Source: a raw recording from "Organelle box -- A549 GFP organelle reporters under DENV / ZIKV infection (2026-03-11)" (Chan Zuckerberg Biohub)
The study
Live A549 human lung adenocarcinoma cells, each well carrying one GFP-tagged organelle marker, are imaged in 3D every 6 h on an Andor Dragonfly spinning-disk confocal, in two uninfected wells, a dengue-infected well and a Zika-infected well per marker.

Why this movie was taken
It is one of 9 fields of the dengue well C6 filmed with this marker; the collection allows comparison with Zika (D6) and uninfected (A6, B6) wells. Nobody chose it for what it shows. Left panel: GFP-tagged GOLGA2, a Golgi marker, as the archive's maximum projection, which may not span the cells' whole depth; gamma 0.7, fixed contrast, brightest parts can saturate. Right panel: label-free phase of the same field, one plane, reconstructed from brightfield. There are 4 frames, at 0, 6, 12 and 18 h after the first; filming began a few hours after virus was added, at an unstated dose. Scale 0.353 µm per pixel. No channel reports which cells are infected. Cells can move, divide or detach unseen between frames. Bleaching, drift and focus are not corrected, and fields of one well may overlap and are not independent replicates.

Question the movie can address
Do the Golgi marker's distribution and brightness, and the cells' shape and number, change over 18 h in a dengue-exposed well, and does any change differ from that in the other wells?

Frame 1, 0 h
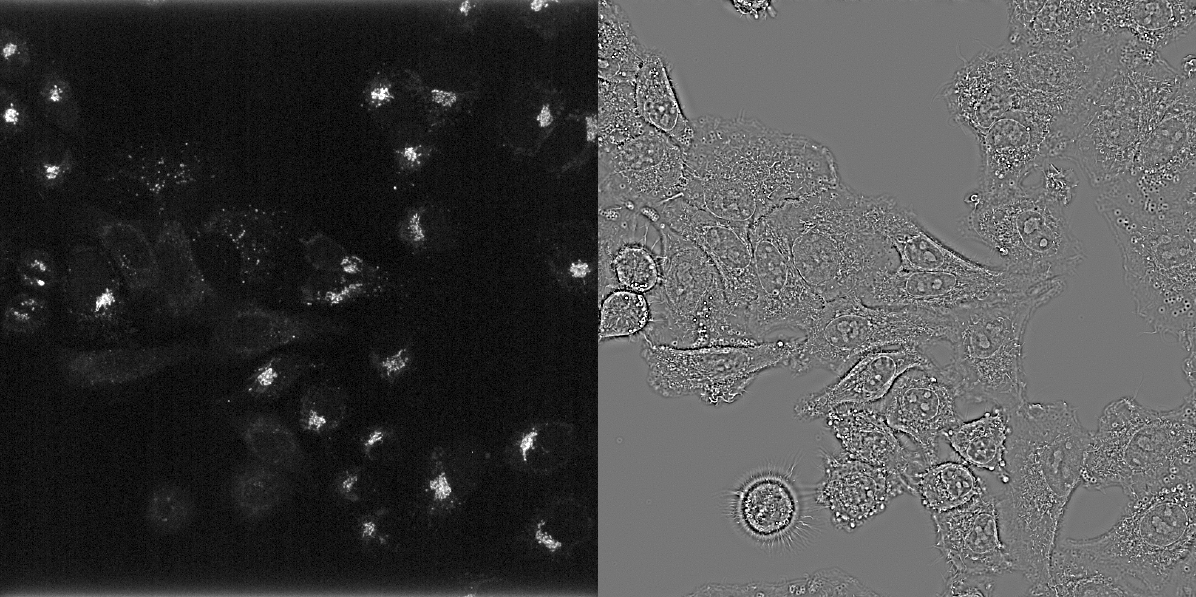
These A549 lung epithelial cells carry GFP on GOLGA2 (GM130), a matrix protein on the cis face of the Golgi that helps tether vesicles arriving from the ER and link stacks into a ribbon. Microtubules and dynein normally gather that ribbon beside the nucleus. In other work, dengue replicates on ER membranes, buds into the ER and matures through the Golgi, so the experiment asks whether exposure alters this organelle. Virus was added hours ago, so this is an early state rather than a pre-infection baseline, and no signal identifies infected cells.

Most labelled cells keep an intact Golgi: GOLGA2 sits in one compact, knotted juxtanuclear cluster. The population is already mixed, though. Two spread cells in the central island have scattered puncta, and several neighbours show only dim, diffuse signal, perhaps from low tag expression or a Golgi outside the projected depth. Dispersal alone therefore cannot be read as infection.

The cells form flat, adherent islands with open space between them. One isolated round cell with radiating retraction fibres has only faint GOLGA2 haze, fitting mitotic Golgi disassembly, though two spread cells beside it are just as dim, so low tag expression would also do. Two adjacent rounded cells each hold GOLGA2 in two separate groups of clumps, as expected of recent daughters rebuilding their Golgi. One granular, blebbed body already lies in the open space, cut by the edge of the field, so some death may precede filming.

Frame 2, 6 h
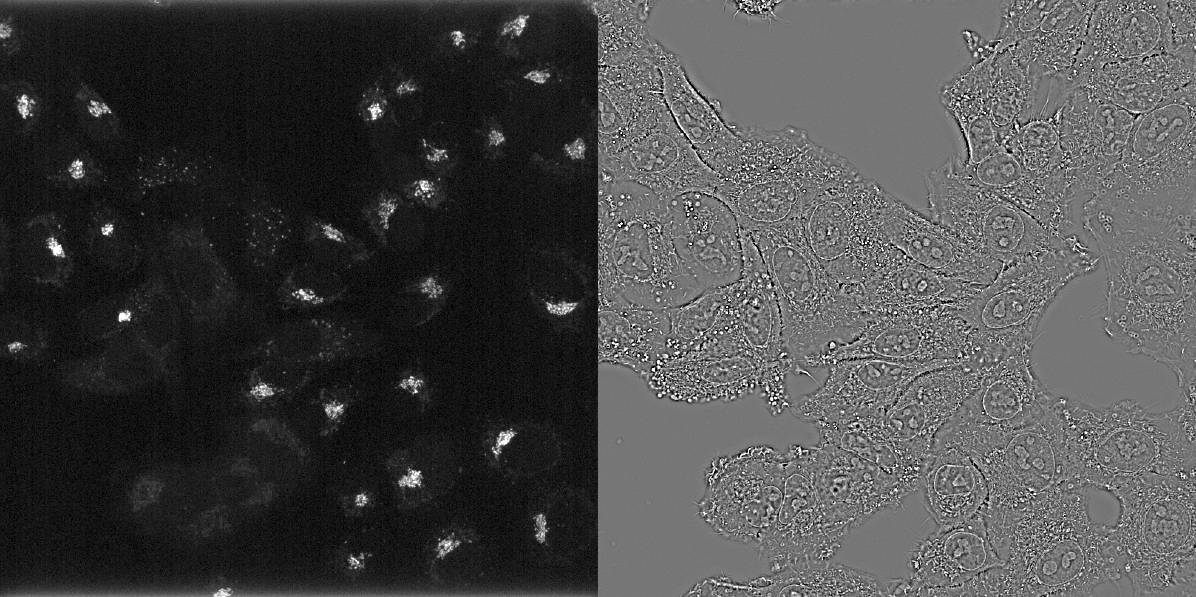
Most cells still hold a single compact Golgi beside the nucleus, so microtubule-based clustering and ribbon tethering appear intact, with no field-wide dispersal and no loss of GOLGA2 signal relative to the area cells cover. The two scattered-puncta cells in the central island persist, making a brief mitotic state an unlikely explanation for them. A neighbour in an area of mostly diffuse signal earlier now shows faint puncta around its nucleus. That could be early fragmentation, but movement, focus or low tag expression could also explain it, and infection cannot be assigned.

The rounded pair has flattened, and compact clusters now lie in that area, which supports daughters finishing Golgi reassembly. Where the isolated round cell stood, two nuclei now lie side by side in spread cytoplasm, each flanked by a patch of haze on its outer side. The cell has therefore probably divided, or else respread as one binucleate cell. Its haze was not just mitotic disassembly, because the signal stays diffuse after flattening; low tag expression inherited by both daughters would explain that.

The islands have spread and partly merged, from about two thirds to three quarters of the field, with clear nuclei and nucleoli, so no widespread cell death is evident.

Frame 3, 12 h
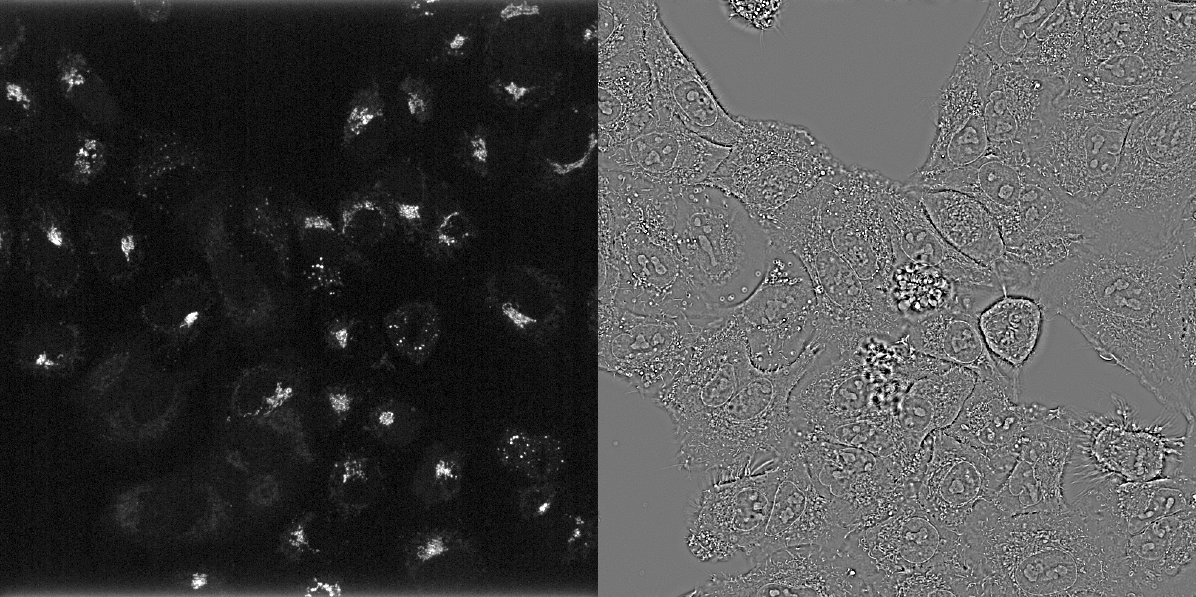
Cells here are now dividing and dying side by side, and both fates can break up the Golgi, while most neighbours keep a compact juxtanuclear cluster. Two rounded cells, one with radiating retraction fibres, carry GOLGA2 as discrete bright puncta throughout the cell and seem to have a bar-like density inside, so they are probably in mitosis. In other cells, CDK1 phosphorylation of GOLGA2 disrupts its tethering complex with p115 and the ribbon breaks up for partitioning (PMC8581157).

A third cell with scattered puncta is a shrunken, blebbed body on the central island, and a second such body lies close by with little distinct signal of its own. These look apoptotic; caspases are known to cleave several golgins (PMC4635215). Dengue could have caused the deaths, but so could ordinary turnover.

A few nearby spread cells have GOLGA2 stretched around the nucleus. One of them has thickened, refractile margins and a granular nucleus without distinct nucleoli, so it may be rounding up in late G2 or prophase, when the ribbon is unlinked in other cells (PMC6664238). In the others, ribbon loosening or altered cell shape remains possible. The earlier scattered-puncta cells remain dim, and the faint-puncta neighbour cannot be traced confidently.

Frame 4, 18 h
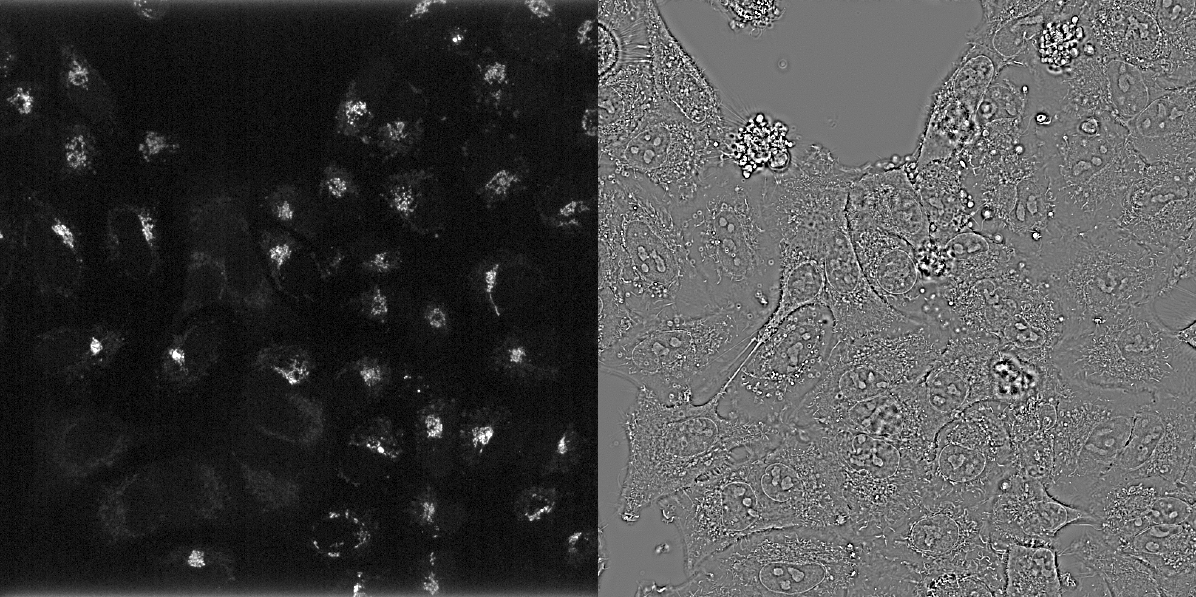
Cell death has become more common, while surviving cells largely keep or rebuild a gathered Golgi. Several more shrunken, blebbed bodies lie on the islands, which fits apoptosis, and their GOLGA2 differs. One in the central island holds only a few bright puncta. Another, on the edge facing open space, has dim, clumped GOLGA2 where a scattered-puncta cell sat at 12 h; that spread cell is gone and fibres still radiate from the body, so the cell probably rounded up and died in place, although a drifting corpse cannot be excluded. A third lies over a small, compact cluster where a living cell held a compact Golgi at 12 h, so scattering need not come before death. The second scattered-puncta cell can no longer be identified, and only haze or compact clusters lie in its area. Dengue could be driving the deaths, as could ordinary turnover or imaging stress.

Both probable mitotic cells are gone, and juxtanuclear clusters now occupy their neighbourhoods, as expected if daughters flattened and fused Golgi fragments back into a ribbon. The stretched Golgi noted at 12 h is no longer evident in that area, which fits a cell that has passed through division and weakens progressive loosening. One spread cell has GOLGA2 fragments ringing an intact nucleus, so dispersal remains cell-specific. A new rounded cell with retraction fibres at the edge of the field suggests that division continues.

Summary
GOLGA2 helps tether incoming vesicles and link Golgi stacks into a ribbon, which microtubule motors gather beside the nucleus. At 0 h most labelled A549 cells hold one compact cluster, but two spread cells already have scattered puncta and others show only haze. By 6 h the islands have spread, the two scattered-puncta cells persist, a rounded pair has flattened with clusters in its area, consistent with daughters finishing Golgi reassembly, and a round haze-only cell has probably divided. At 12 h two rounded, probably mitotic cells carry GOLGA2 as discrete puncta, as expected when mitotic phosphorylation breaks up the ribbon, while two blebbed, probably apoptotic bodies appear on the central island. By 18 h gathered clusters occupy the neighbourhoods of the mitotic cells, more blebbed bodies are present, and one scattered-puncta cell has probably died. Survivors mostly keep a gathered Golgi, although one cell has fragments ringing its nucleus. The cells' cover rises from about two thirds to nearly nine tenths of the field. Dengue's contribution is unproven, because no signal identifies infected cells.

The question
Most Golgi clusters stay juxtanuclear in all four frames, with no field-wide dispersal. GOLGA2 signal per area covered by cells falls about 12% from 0 to 18 h, no more than the 16 to 30% in three uninfected fields from both control wells, so no infection-linked loss is seen; the brightest pixels saturate. Dispersal is confined to individual cells, and no more such cells are evident at 18 h than at 0 h. Resolvable Golgi clusters rise by roughly a third to a half, so cell number probably rises, as it does in the uninfected fields; entry and cluster splitting also contribute.

Death is the clearest difference. At 18 h this field has about five collapsed, blebbed bodies, one of them present at the field edge from 0 h. A second dengue field and one Zika field also hold several, while the three uninfected fields hold none so plainly collapsed at 18 h, although granular, rounded cells do occur there. This suggests virus-associated death in both infected wells, not a dengue-specific effect. It rests on six unblinded fields and one well per virus, so well effects remain possible. In other cell lines dengue and Zika spread GM130 into a diffuse pattern, but at 48 h (PMC8648732), so its absence here may only mean that filming ended too early.

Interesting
1. Scattered GOLGA2 lasts at least 6 h in two spread, interphase-looking cells, and dim puncta remain in their areas at 12 h. At 18 h a blebbed body sits where one of them was. They may lack a linked ribbon, through early infection, stress or a prior defect, and one may have been on its way to death. Persistence to 6 h is fairly certain, the cause is not. Staining dengue NS3 or E with a trans-Golgi marker and tubulin would help, as would counting such cells in uninfected wells.

2. Haze-only cells recur in the same neighbourhood at all four times, and one round haze cell gives way to two adjoining hazy nuclei. Similar cells occur, often in groups, in the uninfected and Zika fields, so infection is not needed to explain them. A clone with low or lost tag expression is likely, though autofluorescence is possible. Recurrence is fairly certain, lineage is not. GOLGA2 antibody staining, genotyping and faster tracking would separate these.

3. Blebbed bodies differ in their GOLGA2: some keep a few bright puncta, one a dim clump, and one lies over a compact cluster. This could mean that Golgi fragments condense as the cell dies, that the tag survives cleavage of the protein, or that signal from a living neighbour shows through. The association is moderately certain. A live caspase reporter, a caspase inhibitor and blots for GOLGA2 fragments, with and without dengue, would test it.

